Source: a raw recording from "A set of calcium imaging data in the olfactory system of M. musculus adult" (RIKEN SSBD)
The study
Two-photon GCaMP calcium imaging in living adult mice, at several levels of the olfactory system, compares activity during nasal airflow (natural breathing, artificial sniffing or continuous flow) and during odors at several dilutions.

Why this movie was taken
It is one recording of many, not chosen for what it shows. It films olfactory bulb glomeruli (mitral/tufted cell dendrites, inferred; GCaMP variant not recorded) with benzaldehyde 1:2000 (inferred from the label 'bz2000') under artificial sniffing, one cycle per 0.6 s (inferred). Stimulus times are not recorded; onset at about 43 s is inferred from signal timing in sampled trials of the series, and the end is unknown. Both panels show the same 481 x 24 µm strip, 0.66 µm per pixel. Top: fluorescence in gray, lightly smoothed. Bottom: dF/F against the mean of 36-41 s, 4 µm blur: black no change, red +30%, yellow +80%, white +150% or more, blue -25%, cyan -50%. 256 frames, 0.109 s apart, each the mean of 3 scans, cover 36.0 to 63.9 s of a 70 s recording. There is no motion or bleaching correction, so movement or focus drift can look like a signal change.

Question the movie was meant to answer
Does glomerular calcium signal change around the odor period or with the sniff cycle, and if so where, when and in which direction?

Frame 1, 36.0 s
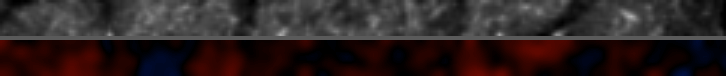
This narrow strip crosses several glomeruli of the mouse olfactory bulb, the neuropil balls where axons of olfactory sensory neurons expressing the same odorant receptor converge on mitral and tufted cell dendrites. GCaMP, inferred to be in those dendrites, gives each glomerulus its finely mottled texture; the dim clefts between them are probably unlabelled periglomerular cells, glia and blood vessels. Sensory axons release glutamate onto the tufts, calcium enters through receptors and voltage-gated channels, and GCaMP brightens. Periglomerular and short-axon cells restrain this drive, so a glomerulus can also fall below its resting level. In other work, sensory neurons respond to airflow pressure as well as odor, so artificial sniffing every 0.6 s may pace the dendrites even in clean air. The experiment asks what benzaldehyde adds to that rhythm, and in which glomeruli.

At 36.0 s, about 7 s before the inferred odor onset, the dendrites are near their resting calcium. Most glomeruli sit slightly above the baseline mean, and a few small patches lie slightly below it. This unevenness could be a moment in the sniff cycle, spontaneous activity, or noise and slight tissue movement; one frame cannot separate them. No glomerulus shows a strong response.

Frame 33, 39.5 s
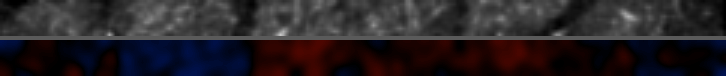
The glomeruli already follow a rhythm before the inferred odor onset: dendritic calcium rises and falls about every 0.60 s, the expected sniff cycle, by roughly 5% either way in the first glomerulus and 6% just past the wide cleft. The second glomerulus and the neighbor beyond the next narrow gap move less, and the strip's end hardly at all.

Each territory keeps its own phase. The first glomerulus peaks about 0.12 s after the one past the wide cleft, and the glomerulus beyond the narrow gap about 0.16 s after it. That is why, around 38.3 s, these two are low while the territory past the cleft is raised. In other work, sensory axons lock to the sniff even without odor, partly through mechanosensation (PMC7378796), so airflow is the likely driver, with receptor type and local inhibition setting phase.

Sideways tissue movement is far too small to produce these swings. Pressure-driven focus change is harder to exclude, but phases that respect glomerular borders fit neural activity better.

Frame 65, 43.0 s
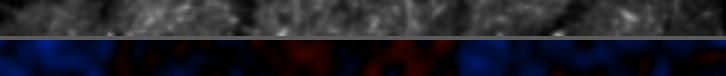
The glomeruli reach the inferred odor onset still following the sniff and without a benzaldehyde response. The territory just past the wide cleft swings between about -7% and +8% every 0.60 s, and the first glomerulus keeps trailing it by about 0.12 s. A moment such as 42.5 s, with the cleft territory raised and its neighbors low, is therefore one phase of the rhythm, not a lasting level.

Averaged over whole sniffs, the resting calcium barely moves. The first glomerulus slips from about +2% to -3% and the one beyond the narrow gap settles near -4%, while the cleft territory stays at zero. These small slow falls could be weakening airflow drive, bleaching or slight focus drift, and because they begin before 43 s they should not be credited to odor-evoked inhibition.

The steady timing differences suggest that each glomerulus receives airflow-driven input on its own schedule, a background against which an odor response must be judged.

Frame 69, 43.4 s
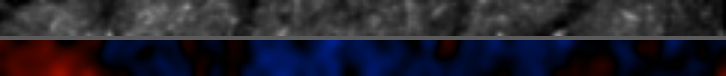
The first glomerulus makes a small turn upward that may be the start of a benzaldehyde response. Its dendritic calcium climbs from about 6% below baseline at 43.0 s to baseline by 43.2 s, which is its usual sniff rise, but then reaches about 9% above baseline at 43.4 s, when that rhythm should be falling. The rise fills the glomerulus and stops near the gap to its neighbor, as expected if sensory axons of one receptor type release glutamate onto shared tufts and calcium enters them.

The glomerulus past the wide cleft goes from about 5% above baseline at 43.1 s to 8% below by 43.4 s. This has the size and timing of its ordinary sniff trough, so there is no need to invoke fresh inhibition.

The upward turn is no larger than the biggest resting swings, so its mistimed phase is the main hint of odor. The timing matches the inferred onset, but spontaneous input could still explain it; growth over the next moments would favor odor.

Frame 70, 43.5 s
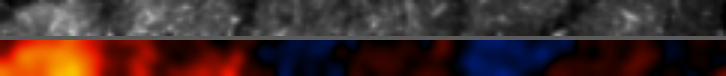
The first glomerulus now responds strongly: its dendritic calcium climbs from about 10% above baseline to about 50%, and to 60% or more at its core, in a single 0.1 s step. The raw GCaMP signal brightens while its texture stays in place, which makes focus drift a poor explanation. So steep a rise across shared tufts probably reflects a synchronized volley of glutamate from sensory axons, as benzaldehyde reaching the epithelium on an inhalation would produce. It is already about six times the resting sniff swing.

The second glomerulus follows, going from slightly below baseline to about 12% above it on average and 20% or more in places. It is raised as far as the wide cleft, so light scattered from its neighbor cannot easily account for it. Its receptors may bind benzaldehyde less well or be reached later.

Just past the cleft, calcium is climbing out of its ordinary sniff trough, while the far part edges above baseline. The next glomerulus remains low, as it was before onset. Later cycles will show whether the response outlasts one sniff.

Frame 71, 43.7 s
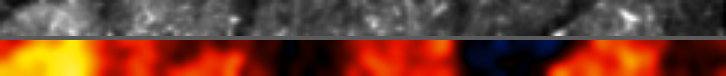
The response spreads to more glomeruli within about 0.1 s. The glomerulus beyond the diagonal cleft jumps from 0-20% above baseline to roughly 30-60%, and its bright dendritic tufts intensify in place. The far part of the territory past the wide cleft rises to about 30-50%, while its near part only returns to around baseline. I had treated that territory as one glomerulus; this split suggests two, receiving different receptor input.

The first glomerulus still leads at about 80-90%, but its climb is slowing, and the second gains modestly. This staggered order would fit receptor types differing in benzaldehyde sensitivity, so that weaker inputs drive their mitral and tufted dendrites later, though slow GCaMP kinetics blur the true latencies.

Between two activated neighbors, the previously low glomerulus stays slightly below baseline, though less so than before. That selectivity argues against a strip-wide focus shift or airflow driving every glomerulus equally, and it gives no sign of fresh inhibition there.

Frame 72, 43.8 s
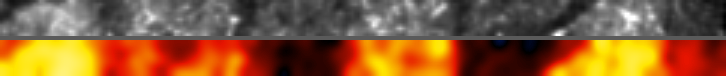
The late-starting glomeruli are now catching up. Dendritic calcium beyond the diagonal cleft climbs to roughly 70-90% above baseline, and the far glomerulus past the wide cleft reaches about 50-80%, with raw GCaMP brightening in place in both. The first glomerulus is leveling near 90-100%, while the second stays around 30-50%. An early but weak response beside later, strong ones counts against my suggestion that the later glomeruli simply receive weaker input; odor access to different parts of the epithelium, receptor kinetics or local inhibition could also set latency.

The dim territory at the strip's end joins in, rising from near baseline to about 25-30%. Its rise is strongest away from the bright neighbor, so scattered light alone is an unlikely source.

The previously low glomerulus drifts up to about baseline, perhaps through weak excitation or spill from its neighbors. The near part past the wide cleft remains almost unresponsive, so recruitment is broad but still selective.

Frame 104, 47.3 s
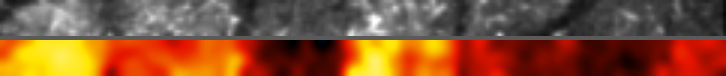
The glomeruli peak and then diverge, and the first is visibly paced by the sniff. Its dendritic calcium keeps pulsing every 0.60 s, cresting at about 100% above baseline by 44.3-44.9 s and 82% by 47.3 s, with troughs falling from 70-75% to 50%. These are several times the resting swings, so each artificial inhalation probably carries odor in and triggers a glutamate volley.

Beyond the diagonal cleft calcium surges to about 135% at 44.0 s, is near 40% by 45.1 s and about 10% by 46.7 s. The strip's end also peaks early, at about 105% at 44.1 s, before dropping to 30%. The far glomerulus past the wide cleft reaches 125-145% on average near 44.5 s and fades slowly to 60-90%; the second falls from 85-95% to 35-50%. The previously low glomerulus climbs in steps to about 75% at 45.2 s, with its own tufts brightening, so it is truly recruited late.

Transient and sustained glomeruli side by side fit known diversity in glutamate drive onto these tufts (PMC8059884), probably through receptor adaptation. The near part past the cleft gains only 10-17%.

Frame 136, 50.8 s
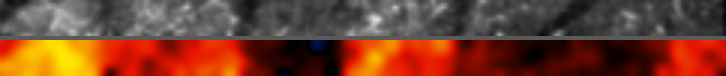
The glomeruli settle into sniff-paced activity on a slowly declining plateau. The first swings between about 75% and 40% above baseline on every 0.60 s cycle, while its average eases only from about 63% to 59%, so its drive is well sustained. The far glomerulus past the wide cleft adapts more, its two parts falling from about 80% and 50% to 53% and 35%. The second slips slightly, and the strip's end holds near 26%, so uniform bleaching is not the main cause.

The pulses are no longer in their resting order. The first glomerulus now peaks together with the near part past the cleft, which it trailed by about 0.12 s before odor, and the late-recruited glomerulus pulses almost half a cycle out of step with both. Benzaldehyde thus seems to shift when a glomerulus fires within the sniff as well as how strongly, perhaps through receptor kinetics or local inhibition.

The late-recruited glomerulus fades from about 27% to 13%. The near part past the cleft ripples by about 3% around a level slightly above baseline, with no lasting suppression. No shared collapse marks odor offset.

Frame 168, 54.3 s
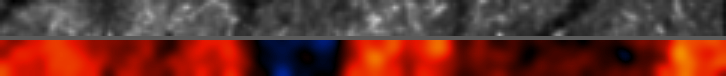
The first glomerulus keeps following each sniff while its drive slowly weakens: crests fall from about 73% to 61% above baseline and troughs from 36% to about 30%. Its 32% at 54.3 s is a trough, so it is not in a steep decline. The second glomerulus stays near 20-30% with smaller pulses in step, and the far glomerulus past the wide cleft eases from about 50% to 40% in its brighter part, with little sniff ripple.

The strip's end goes the other way, its average rising from about 27% to 35%. It pulses nearly in antiphase with the first, reaching 42% at 54.3 s as the first bottoms out. Lateral inhibition could create such alternation, but inputs arriving at different times in the sniff would too. Its slow gain fits a facilitating input, one of the patterns known for glutamate drive here (PMC8059884).

The near part past the cleft averages zero and swings about 4% either way, so its low moments at 53.1 and 54.3 s are sniff troughs, not growing inhibition. Odor offset has not come, because every sustained responder is still active.

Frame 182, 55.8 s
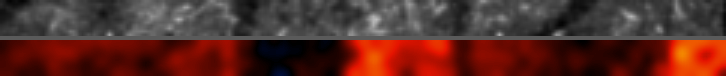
The first glomerulus begins to lose its odor drive. Its sniff pulses are regular through 54.5 s and 55.1 s, at about 60% above baseline with a trough of 27% between them, but the next, due at 55.6-55.7 s, reaches only about 29% and calcium slides to 12% by 55.8 s. A halved pulse arriving on schedule suggests that the inhalation still came but released much less glutamate.

The second glomerulus weakens with it, its cleft side falling from about 37% to 15%. The far glomerulus past the wide cleft is still near 43% at 55.6 s and 35% at 55.8 s in its brighter part, and the strip's end reaches its strongest late level, about 46%, at 55.6 s. A strip-wide focus shift therefore fits poorly.

The near part past the cleft keeps its small ripple, back at slightly above baseline with each pulse of the first, so its rhythm persists as the odor response falters. The first two glomeruli could be sensing the end of odor earlier, or could have adapted; one missed crest cannot separate these.

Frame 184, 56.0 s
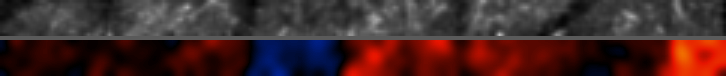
The first glomerulus has nearly lost its excess calcium: its dendrites lie about 4% above baseline at 55.9 and 56.0 s, and the second at about 3-8%. The last weak pulse came near 55.6 s, so this is the expected trough before the next sniff at about 56.2 s; the trough itself is far lower than the 27% seen a second earlier. The sniff rhythm need not have stopped, but each inhalation now brings less excitation.

The far glomerulus past the wide cleft starts to follow, falling within 0.1 s from about 31% to 20% in its brighter part and from 22% to 14% in the other. The strip's end slips from its 46% crest to about 35%. With four glomeruli losing calcium within half a second of each other, a shared cause such as odor leaving the nose becomes plausible.

The near part past the cleft is about 7% below baseline, the bottom of its usual cycle. The late-recruited glomerulus is just past a small crest of about 17%, as its out-of-step sniff phase predicts, which argues against a focus shift.

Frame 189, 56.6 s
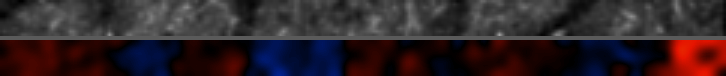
The odor-driven activity is collapsing across the strip. The far glomerulus past the wide cleft falls from about 20% above baseline to 4% in its brighter part and from 12% to 3% in the other, and its tufts dim in place, so glutamate drive is probably ending and GCaMP is reporting calcium clearance. The second glomerulus slips to about 4% below baseline on one side and 4% above on the other, and the strip's end falls from 32% to 22%. Since these glomeruli had adapted at very different speeds, their near-common fall from about 55.5 s fits the end of odor better than adaptation.

The first glomerulus still rises to about 12% at 56.1-56.2 s, one sniff after its weak 55.6 s pulse, then returns to 3-6%. The near part past the cleft also peaks, at about baseline, near 56.2-56.3 s before falling again. Airflow thus continues to pace these dendrites as the larger odor signal disappears.

The strip's end remains clearly active, so odor may be clearing unevenly from the epithelium, or its receptors may release benzaldehyde more slowly.

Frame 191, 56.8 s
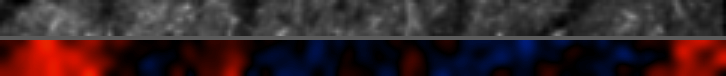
The first glomerulus is driven by the next sniff: its dendritic calcium climbs from about 6% above baseline at 56.6 s to 16% at 56.7 s and 23% at 56.8 s, reaching 30% at its core. Its tufts brighten in place and the rise ends at the gap to the second glomerulus, so a fresh glutamate volley from its own sensory axons is the likeliest cause. It comes 0.6 s after the 56.2 s pulse, keeping the rhythm, and is about twice as large, so this glomerulus is recovering drive just after the others lost it.

Residual odor could explain that, but so could airflow acting on receptors or dendrites released from adaptation or inhibition.

The far glomerulus past the wide cleft and the late-recruited one lie at or just below baseline, and the strip's end eases from about 21% to 17%, so a strip-wide focus shift fits poorly. The near part past the cleft rises from about 10% below baseline to 3% below, its usual sniff swing on a slightly lower level.

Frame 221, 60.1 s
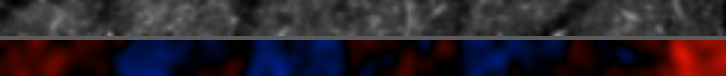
The first glomerulus mounts a renewed response, made of sniff pulses on a raised level. Its average climbs from about 20% to 33% above baseline near 58.5 s, with crests of about 33-40% every 0.60 s, then eases to about 23%; the low point of 7% at 60.1 s is a trough. Because most other glomeruli have returned to baseline, this is probably a delayed rebound in its own input or excitability, driven by airflow or by odor trapped near its receptors.

Its timing has shifted as well. It now crests about 0.15 s before the near part past the wide cleft, having peaked with it during the main response and trailed it before odor. Lingering changes in receptor drive or inhibition could advance the pulse.

Only the second glomerulus's cleft side shares part of this course, touching about 15% near 59.1 s. The near part past the cleft cycles between about -8% and baseline. The strip's end dips to about 10% near 58 s and regains 20-25%. With the far glomerulus at zero, the common odor response appears over.

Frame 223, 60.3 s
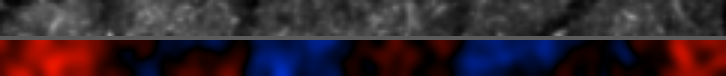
The first glomerulus receives its next sniff volley: dendritic calcium climbs from about 7% above baseline at 60.1 s to 12% at 60.2 s and 20% at 60.3 s. Its tufts brighten in place and the rise fades out toward the second glomerulus, so glutamate from its own sensory axons is the likely source. The pulse follows the previous crest at 59.7 s by about 0.6 s, so it continues the established rhythm, at a lower level than the 40% crests near 58 s.

The second glomerulus rises in step but weakly, from about 6% below baseline to baseline on its side nearer the first. The near part past the wide cleft is still near its trough, about 9% below baseline, because it now crests slightly after the first. The late-recruited glomerulus is about 8% low. These separate phases argue against a strip-wide focus shift.

Airflow alone could sustain pulses of this size, since they are only about twice those before odor. The strip's end holds near 16-19% and shows no clear pulse here.

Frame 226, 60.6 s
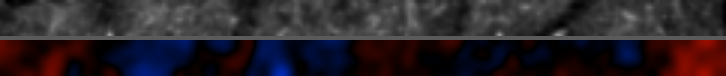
The first glomerulus completes another brief pulse. Its dendritic calcium crests at about 21% above baseline at 60.3-60.4 s, falls to 13% at 60.5 s and is 5% above by 60.6 s, still settling toward its trough. A short glutamate volley followed by calcium clearance would produce this, and crest follows crest by 0.62 s, close to the 0.6 s cycle. So quick a fall shows that the indicator can resolve single sniffs, which means the long plateaus seen earlier needed repeated input instead of slow dye clearance alone.

The second glomerulus sinks with it to about 6% below baseline on its nearer side. The near part past the wide cleft lifts from 9% below baseline to 3% below at 60.4 s and then drops back, slightly behind the first. The late-recruited glomerulus instead recovers from 9% below to baseline, nearly in antiphase, as it did during the odor response. The strip's end eases from about 19% to 14%. These ordered phases are poor evidence for a focus shift and good evidence for glomerulus-specific sniff timing.

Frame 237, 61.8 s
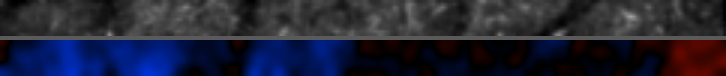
The first glomerulus sinks below its resting level while still following the sniff. Small crests arrive on time, about 11% above baseline at 60.9 s and at baseline by 61.5 s, but each trough is deeper, reaching about 11% below at 61.8 s. Drive is therefore shrinking around a continuing rhythm. Adapted sensory axons, lingering inhibition or slight focus drift could lower the level; the second glomerulus is also about 13% low on its nearer side.

The far glomerulus past the wide cleft now shows its own sniff pulse, about 12% at 61.2 s, in step with the near part beside it, and is back at baseline by 61.8 s. The late-recruited glomerulus is about 7% low at that crest and recovers as the far one falls. It also trailed by about 0.2 s before odor, so this alternation is its usual sniff phase and needs no new lateral inhibition.

The strip's end crests near 25% at 61.2 s and falls to about 10%, still the only clearly raised glomerulus. The remaining signals look like airflow pacing with a slow residue of the odor response.

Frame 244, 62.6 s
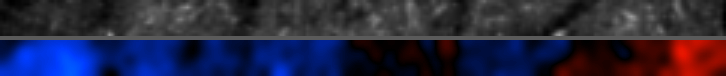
The first glomerulus sinks well below its resting level: its dendritic calcium slides from about 11% below baseline at 61.8 s to 22% below by 62.6 s, its tufts dimming in place, with only a faint sniff crest near 62.2 s. Bleaching is too slow for so local a fall. Lost resting drive from adapted sensory axons or lingering inhibition is more likely, and the shrinking pulse favors weaker input: in other work, suppression of these dendrites usually came with reduced glutamate (PMC8059884). A local focus change is still possible.

The second glomerulus stays about 7-13% low and the near part past the wide cleft 7-12% low, so the deepening is specific to the first.

The far glomerulus pulses to about 12% at 62.2-62.3 s, two sniffs after its 61.2 s crest, and returns to baseline by 62.6 s. The late-recruited glomerulus is about 8% low at that crest, its usual phase relation. The strip's end rises from about 12% to 21%, so its low level at 61.8 s was a trough. Sniff-driven input therefore still reaches parts of the strip as the first glomerulus quietens.

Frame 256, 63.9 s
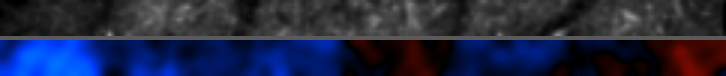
The odor-driven activity has run out, leaving most glomeruli at or below their pre-odor calcium. The first deepens to about 26% below baseline, and nearer 30% at its core, with its sniff pulses almost gone; a rhythm that fades together with the level suggests lost sensory drive, although inhibition or a local focus change could do the same. The second glomerulus and the near part past the wide cleft stay about 8-14% low. The far glomerulus and the one beyond the diagonal cleft lie at baseline, so strip-wide bleaching is not the cause.

The strip's end, the longest holdout, falls from about 20% to 10% above baseline. The far glomerulus still makes small crests, about 8% at 62.8 s and 5% at 63.5 s, one sniff apart and in step with the near part beside it, while its late-recruited neighbor is lowest near the first of them, keeping its own phase.

Calcium rose near the inferred odor onset, selectively and with glomerulus-specific decay, and fell together near 55.5-56.5 s. Sniff pacing runs throughout, and what slowly remains is the recovery from that response.

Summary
Each glomerulus collects axons of sensory neurons expressing one odorant receptor onto mitral/tufted dendrites. Glutamate from these axons raises dendritic calcium, which GCaMP reports, while local interneurons can restrain it. From 36.0 to 43.3 s the dendrites already rose and fell about every 0.60 s, by 5-6% either way in the most rhythmic glomeruli. The first and second glomeruli rose at 43.4-43.5 s; the one beyond the diagonal cleft and the far one past the wide cleft joined by 43.7 s, the strip's end by 43.8 s, and a late-recruited one peaked near 45.2 s. Peaks reached about 100% in the first, 135% beyond the diagonal cleft, 145% in the far one and 105% at the strip's end; the territory just past the wide cleft gained at most 17%. Decay then differed: beyond the diagonal cleft calcium was near 10% by 46.7 s, while the first pulsed with every sniff on a sustained level. From about 55.5 to 56.7 s the sustained responders fell nearly together. The first revived to 33-40% around 57.4-59.1 s, then sank to 26% below baseline, while the strip's end stayed raised. Receptor adaptation, odor clearance and inhibition probably combine here.

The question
Yes to both parts. Around the inferred odor onset most glomeruli rise, within borders that match anatomy (compare 36.0 with 43.7 s). The common fall from about 55.5 s suggests that odor ended near then, a response window of about 12 s, though no stimulus record confirms it. The sniff cycle is also clear: a 0.60 s rhythm runs before, during and after the response, strongest in the first glomerulus during odor (75% to 40% on each cycle near 49 s). Sideways movement is too small to cause it, and glomeruli differ in phase; pressure-driven focus change is not fully excluded. Decreases are modest and late: the territory past the wide cleft merely cycles around baseline until about 56 s, and the first glomerulus goes below rest from about 61.3 s. In a separate recording of the same strip with increased airflow, the same glomeruli rose from about 43.8 s, but less (about 60% in the first, 40% in the far one, 10% at the strip's end), and fell near 56 s. The larger response here therefore points to benzaldehyde. The late-recruited glomerulus is the exception, reaching about 75% in both, so its rise may owe much to airflow. One trial of each cannot settle this.

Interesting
1. Odor appears to shift timing as well as strength. Before odor the first glomerulus peaked about 0.12 s after the territory past the wide cleft; during odor the two peaked together, and from 57 to 61 s the first led by 0.1-0.15 s. In the increased-airflow recording the lag stayed near 0.15 s. This would fit a phase code for odor, set by receptor kinetics or local inhibition. I am fairly sure of the shift in this trial. Repeated trials with a recorded sniff signal would test whether it depends on the odor.

2. Response size and duration separate. The glomerulus beyond the diagonal cleft reached 135% yet faded within about 3 s; the strip's end fell from 105% to 26%, then regrew to 46% at 55.6 s. Adapting and facilitating glutamate inputs are known in other work (PMC8059884). I am sure of the pattern, not the cause. Imaging axon terminals and dendrites together would separate input from local processing.

3. The first glomerulus ended deepest below rest, with its sniff pulses almost gone. The same glomerulus also fell to about 20% below rest after the increase in airflow ended, so this may be lost resting drive from adapted axons, or lingering inhibition. I am moderately sure, since focus change may contribute. Glutamate imaging with GABA receptor blockers and a longer recording would test it.

